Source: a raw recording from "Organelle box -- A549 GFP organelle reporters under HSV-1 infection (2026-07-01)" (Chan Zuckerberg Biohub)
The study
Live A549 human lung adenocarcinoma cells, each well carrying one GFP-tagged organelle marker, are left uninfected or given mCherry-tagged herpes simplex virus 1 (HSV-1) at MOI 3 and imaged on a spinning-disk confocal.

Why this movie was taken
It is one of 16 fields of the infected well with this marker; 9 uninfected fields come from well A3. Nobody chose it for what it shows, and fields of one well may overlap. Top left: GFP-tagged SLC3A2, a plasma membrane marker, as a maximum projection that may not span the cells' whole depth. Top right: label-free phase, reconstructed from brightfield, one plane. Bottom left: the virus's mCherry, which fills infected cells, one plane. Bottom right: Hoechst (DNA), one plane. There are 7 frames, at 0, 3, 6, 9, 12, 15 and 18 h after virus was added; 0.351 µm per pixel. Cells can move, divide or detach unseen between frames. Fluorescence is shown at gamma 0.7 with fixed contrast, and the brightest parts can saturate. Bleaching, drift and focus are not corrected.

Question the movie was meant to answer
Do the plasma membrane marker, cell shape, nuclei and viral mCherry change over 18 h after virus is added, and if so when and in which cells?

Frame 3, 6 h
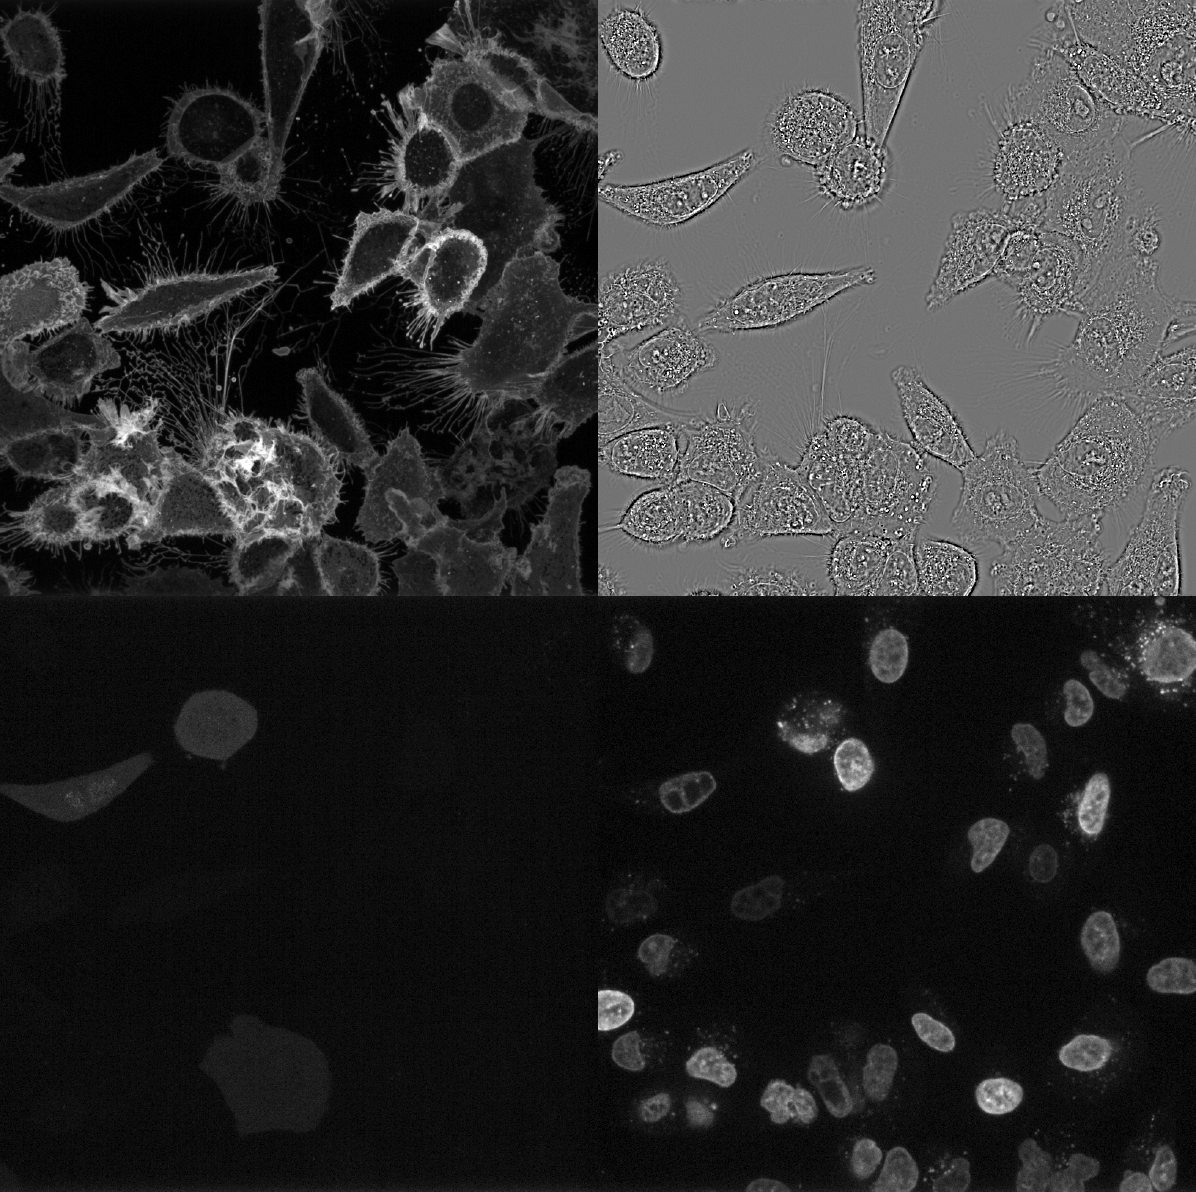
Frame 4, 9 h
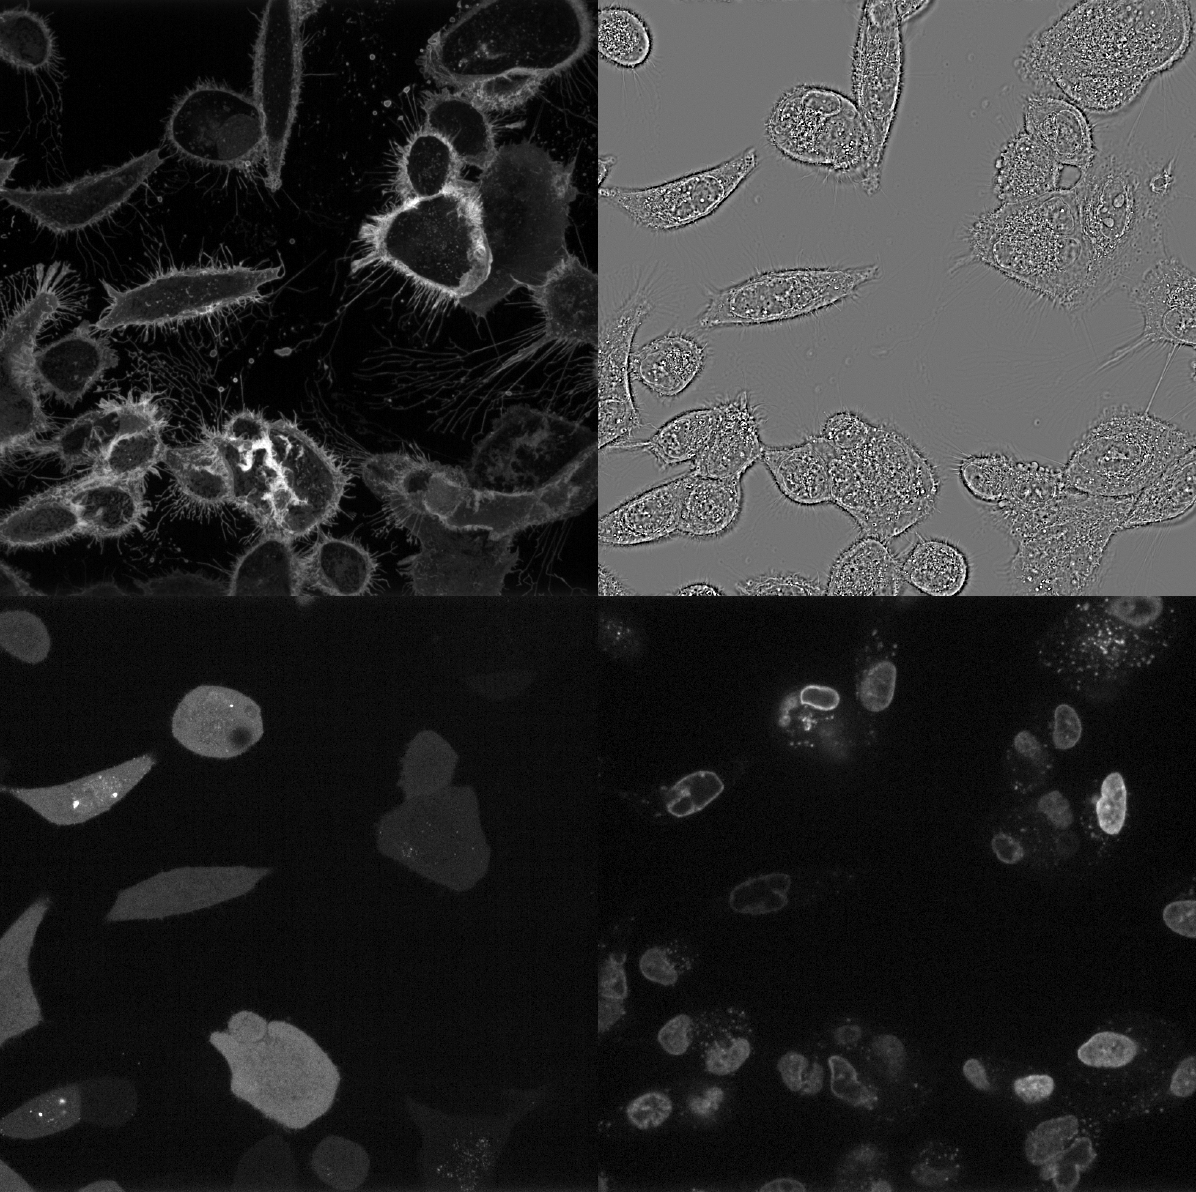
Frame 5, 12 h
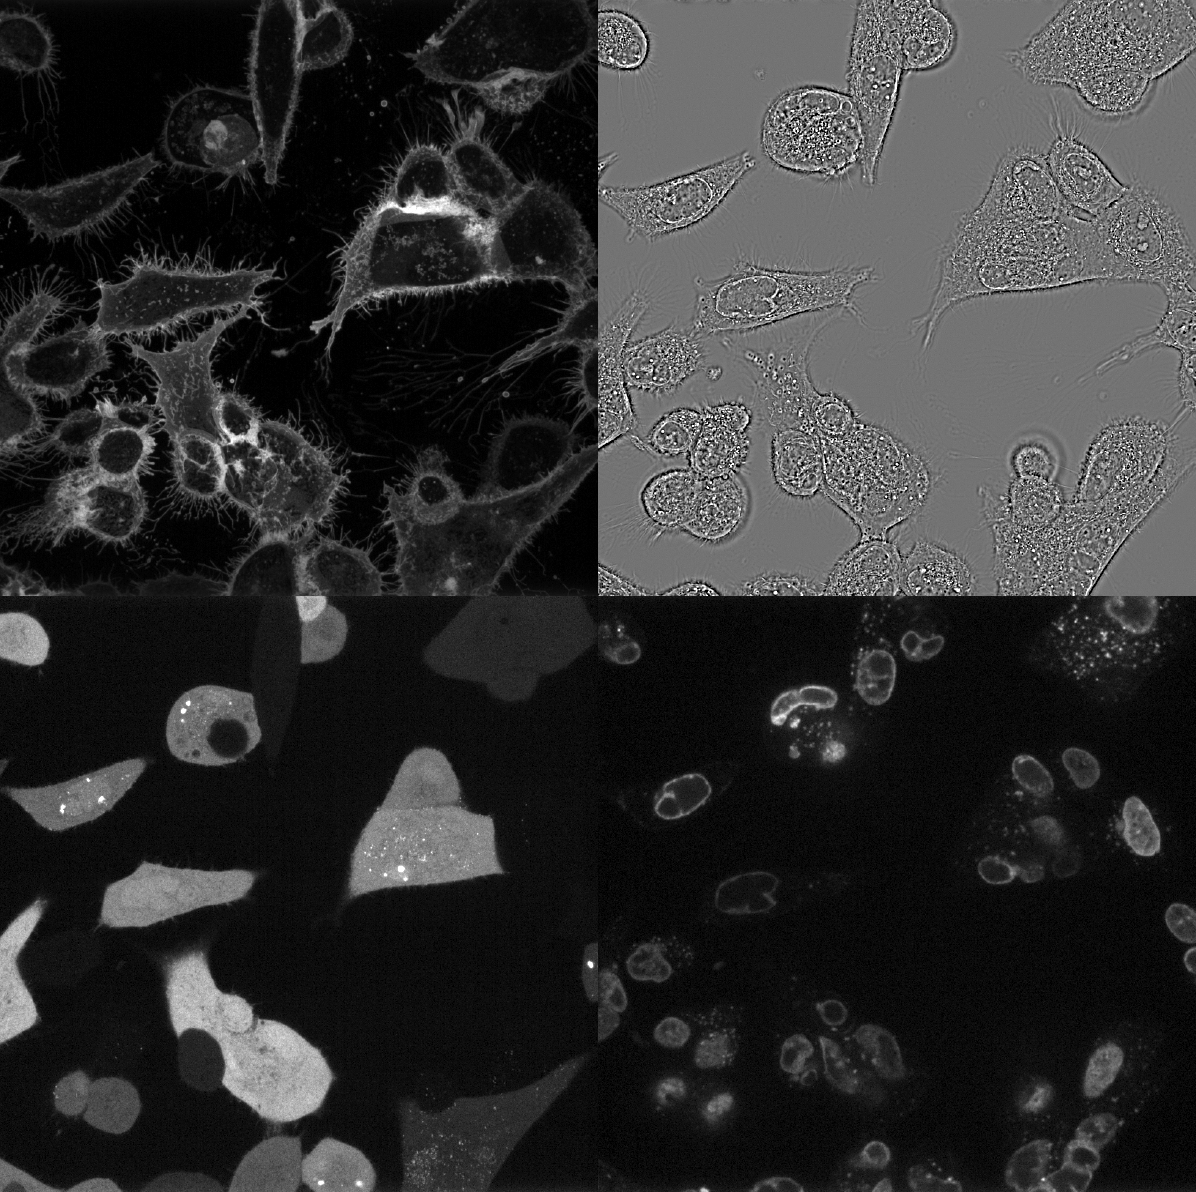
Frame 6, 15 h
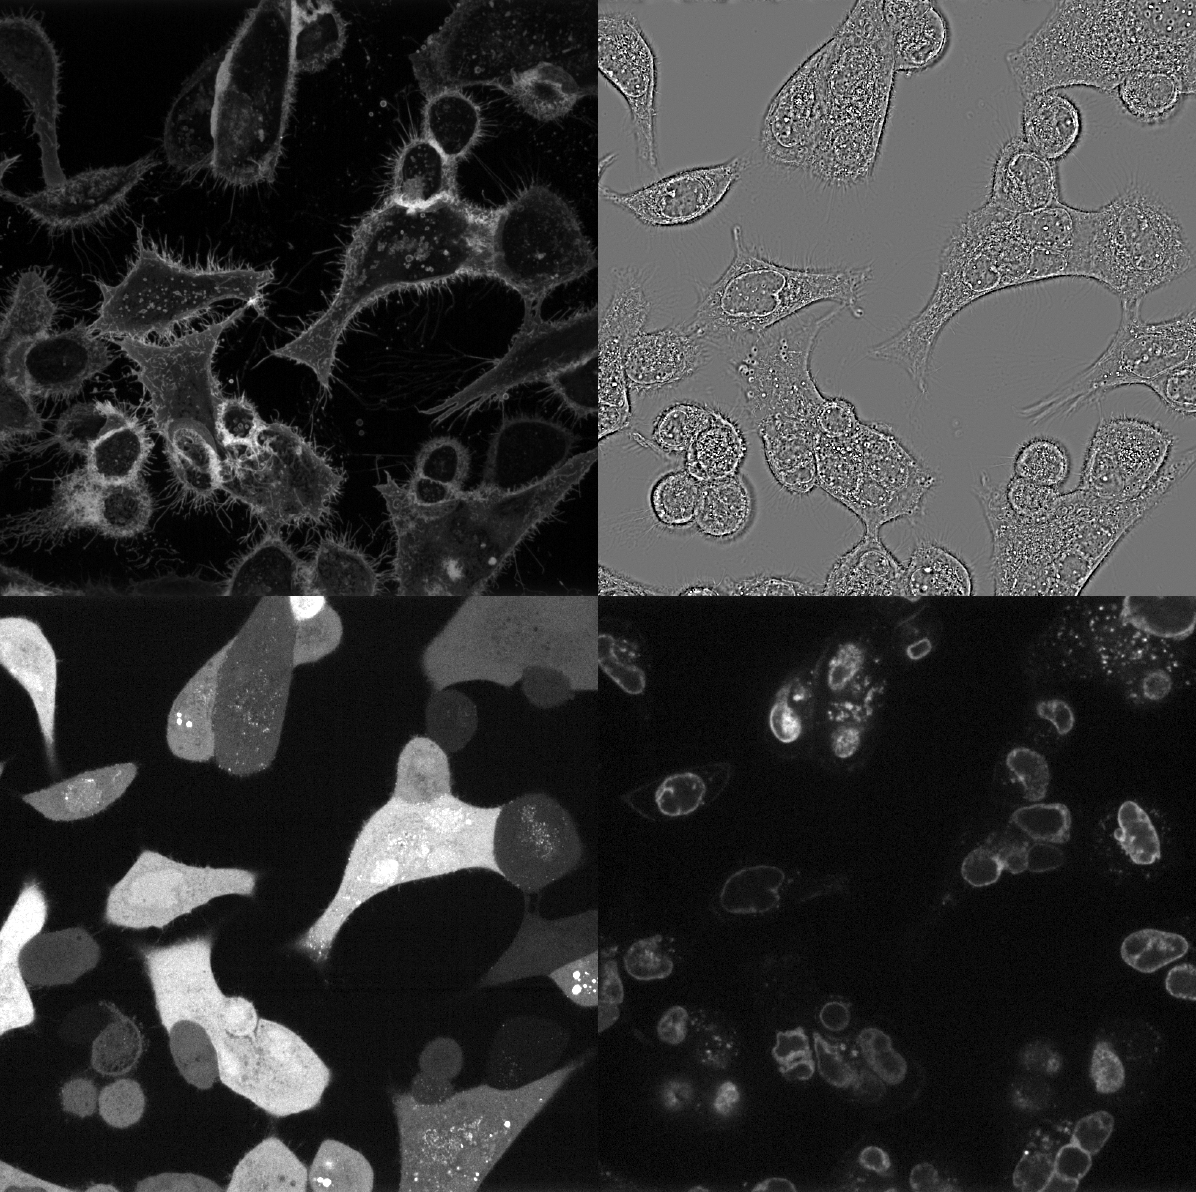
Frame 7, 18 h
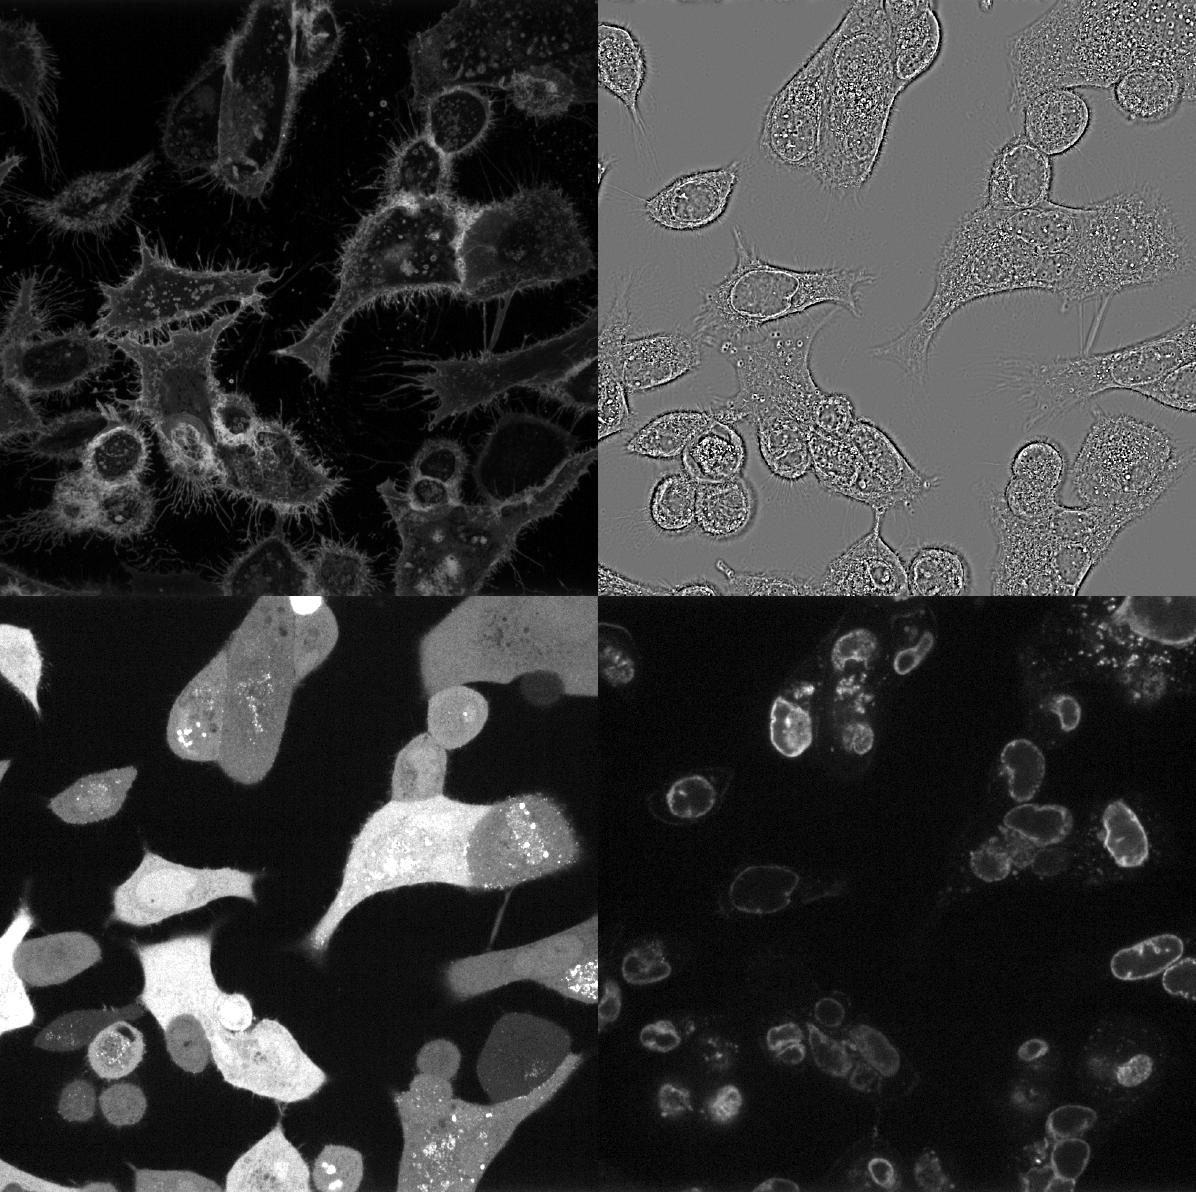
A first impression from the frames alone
Fusion looks selective: one body forms, then keeps sharp cytoplasmic borders with touching infected neighbours for 9 h. Seen: two mCherry-negative neighbours at 6 h become one body at 9 h with a continuous SLC3A2 rim, uniform mCherry and several nuclei. From 12 to 18 h adjoining cells keep sharp mCherry steps, even after they make mCherry themselves. Known: HSV-1 fusion needs gB, gD and gH/gL, and wild-type strains usually fuse cells sparingly. Inference: infection plus contact is not enough, so partner state, receptor or timing of infection may gate fusion. Fusion itself fell between frames and was not seen.

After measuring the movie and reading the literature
Infected cells fuse with some neighbours, not others
In herpes-infected lung cells a few touching cells appear to merge into one many-nucleated body while adjoining infected cells stay separate for hours, but such separation is the usual outcome in this well and at least one border opened late, so choosiness between partners is not shown.

Partner selectivity cannot be tested directly here: there is no readout of receptor, glycoproteins or contact pores, and the fusion fell between frames. What can be tested is whether the body and borders are real and whether unfused borders are unusual.

The observation largely holds. At 6 h there are distinct SLC3A2-rimmed cells with almost no viral mCherry. At 9 h one rim encloses one body with flat mCherry (11 of 12 points 5.4-6.3), and four nuclei lie inside by 12 h. A third nuclear outline at 6 h suggests more than two contributors, or a cell already multinucleate. Fusion is inferred.

Both borders persist to 18 h. The right one is as narrow as the body's free edge, at 79/16 (15 h) and 81/39 (18 h). Only the upper border separates two positive cells for 9 h; the right cell was negative until after 12 h. Published variation in viral expression would make such steps visible.

Unfused borders are not unusual. In four infected fields of this one well, 22 touching positive pairs with a clear step at 12 h could be judged at 18 h, by eye and unblinded. Twenty kept it and two lost it, one clearly. At loss rates from 1/22 to 4/23, two of two borders persist by chance with probability 0.91 to 0.68. The main body therefore gives no evidence for selection.

The clear loss is in B_3_8. Neighbours touching since 6 h had levels of 16 and 32 at 12 h, then 35 and 37 at 15 h, and 35 and 40 at 18 h. So an unfused contact can apparently open late, while another border of that group stayed sharp. One B_3_4 flap behaves similarly but less cleanly.

Against my reading: loss is rare, and equal brightness is not proof of fusion. A B_3_4 strip matched its neighbour at 15 h and was distinct again at 18 h. The 12 h brightness ratio did not separate lost from kept borders (p=0.57, three against nineteen, including that strip), which is too few to decide. Two uninfected fields showed no comparable body by eye, without a border test.

mCherry is one unaveraged plane with little clipping, so projection or scaling did not make the steps.

The best explanation is sparse, asynchronous fusion. 'Infection plus contact does not promptly cause fusion' is supported; 'partner state gates fusion' is untested. No paper comes with the record and no strain is named. The nearest paper opened, PMC5962101, already says fusion is rare and discusses partner preference and nectin-1 loss; what remains new is a live count of individual borders.

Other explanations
1. True partner selectivity as the main cause of these borders, about 18%. FOR: low loss rate (2 of 22), and the B_3_8 body opened one border while another stayed sharp (ratio about 0.5) at 12-18 h. AGAINST: no measured property separates fused from spared pairs. The only one tried, the 12 h brightness ratio, gave medians 0.62 (n=3) vs 0.47 (n=19), p=0.57; it counted the strip later reclassified as persisting and is far too small to exclude a difference.
2. The body was already multinucleate at 6 h, or is overlapping unfused cells, about 10%. FOR: third nuclear outline at 6 h. AGAINST: separate GFP rims become one and mCherry is flat in one plane. Both parents were near-negative at 6 h, so no mixing was observed.
3. Narrow pores leaking mCherry into the right cell, about 5%. FOR: right cell 1.6, 12.1, 36.2 at 12, 15, 18 h. AGAINST: the body does not fall, there is no gradient at the border at 15 h, and isolated cells also switch on.
4. Projection, scaling or saturation, about 2%. mCherry is one plane, clipping 0-4% in the sampled body, the steps appear in raw frames with no averaging, and the edge is as sharp as the free edge.
The percentages overlap.

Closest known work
Nearest: PMC5962101 (opened by passages; Vero/BHK cells). Same: fusion is rare in ordinary HSV-1 infection; salubrinal-induced fusion rises with MOI, suggesting infected cells prefer infected partners; gKsyn mutants also prefer infected partners and gBsyn mutants uninfected ones; nectin-1 is downregulated on infected cells. Differs: fixed or flow endpoints with drug or mutants. Left as new: a live count of individual borders between infected A549 cells (20 of 22 kept from 12 to 18 h), a descriptive addition.
PMC6570482 (opened by passages). Same: infected cells vary in onset and rate of viral expression, which explains unequal mCherry. Differs: mainly fibroblasts, no fusion.
PMC13556964 (opened by passages; review). Same: clinical isolates rarely form syncytia, mutants do. Differs: no individual borders.
PMC4810564 (opened by passages). Superinfection exclusion of virions, not cell-cell fusion.
PMC10950026 (abstract only). gD downregulates nectin-1 in keratinocytes; a possible mechanism, not tested here.
PMC10374626 (searched for fusion terms): no relevant passage.

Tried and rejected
The automated border census over-split cells at halos, puncta and nuclei; its counts are not used, only its sites as candidates for scoring by eye. The scoring was by one unblinded reader. A third apparent step loss (B_3_4 strip) was withdrawn after close-up. The B_3_8 right-hand cell stays ambiguous: 12 h step, weaker line at 15 h, graded at 18 h. mCherry conservation in B_3_8 was uninformative because synthesis continues. A possible extra fusion in the main field's lower-left body (area 1.3 to 60.8 while body went 25.7 to 54.2) could be spreading and is not counted. Multinucleation in uninfected fields was judged by eye only.

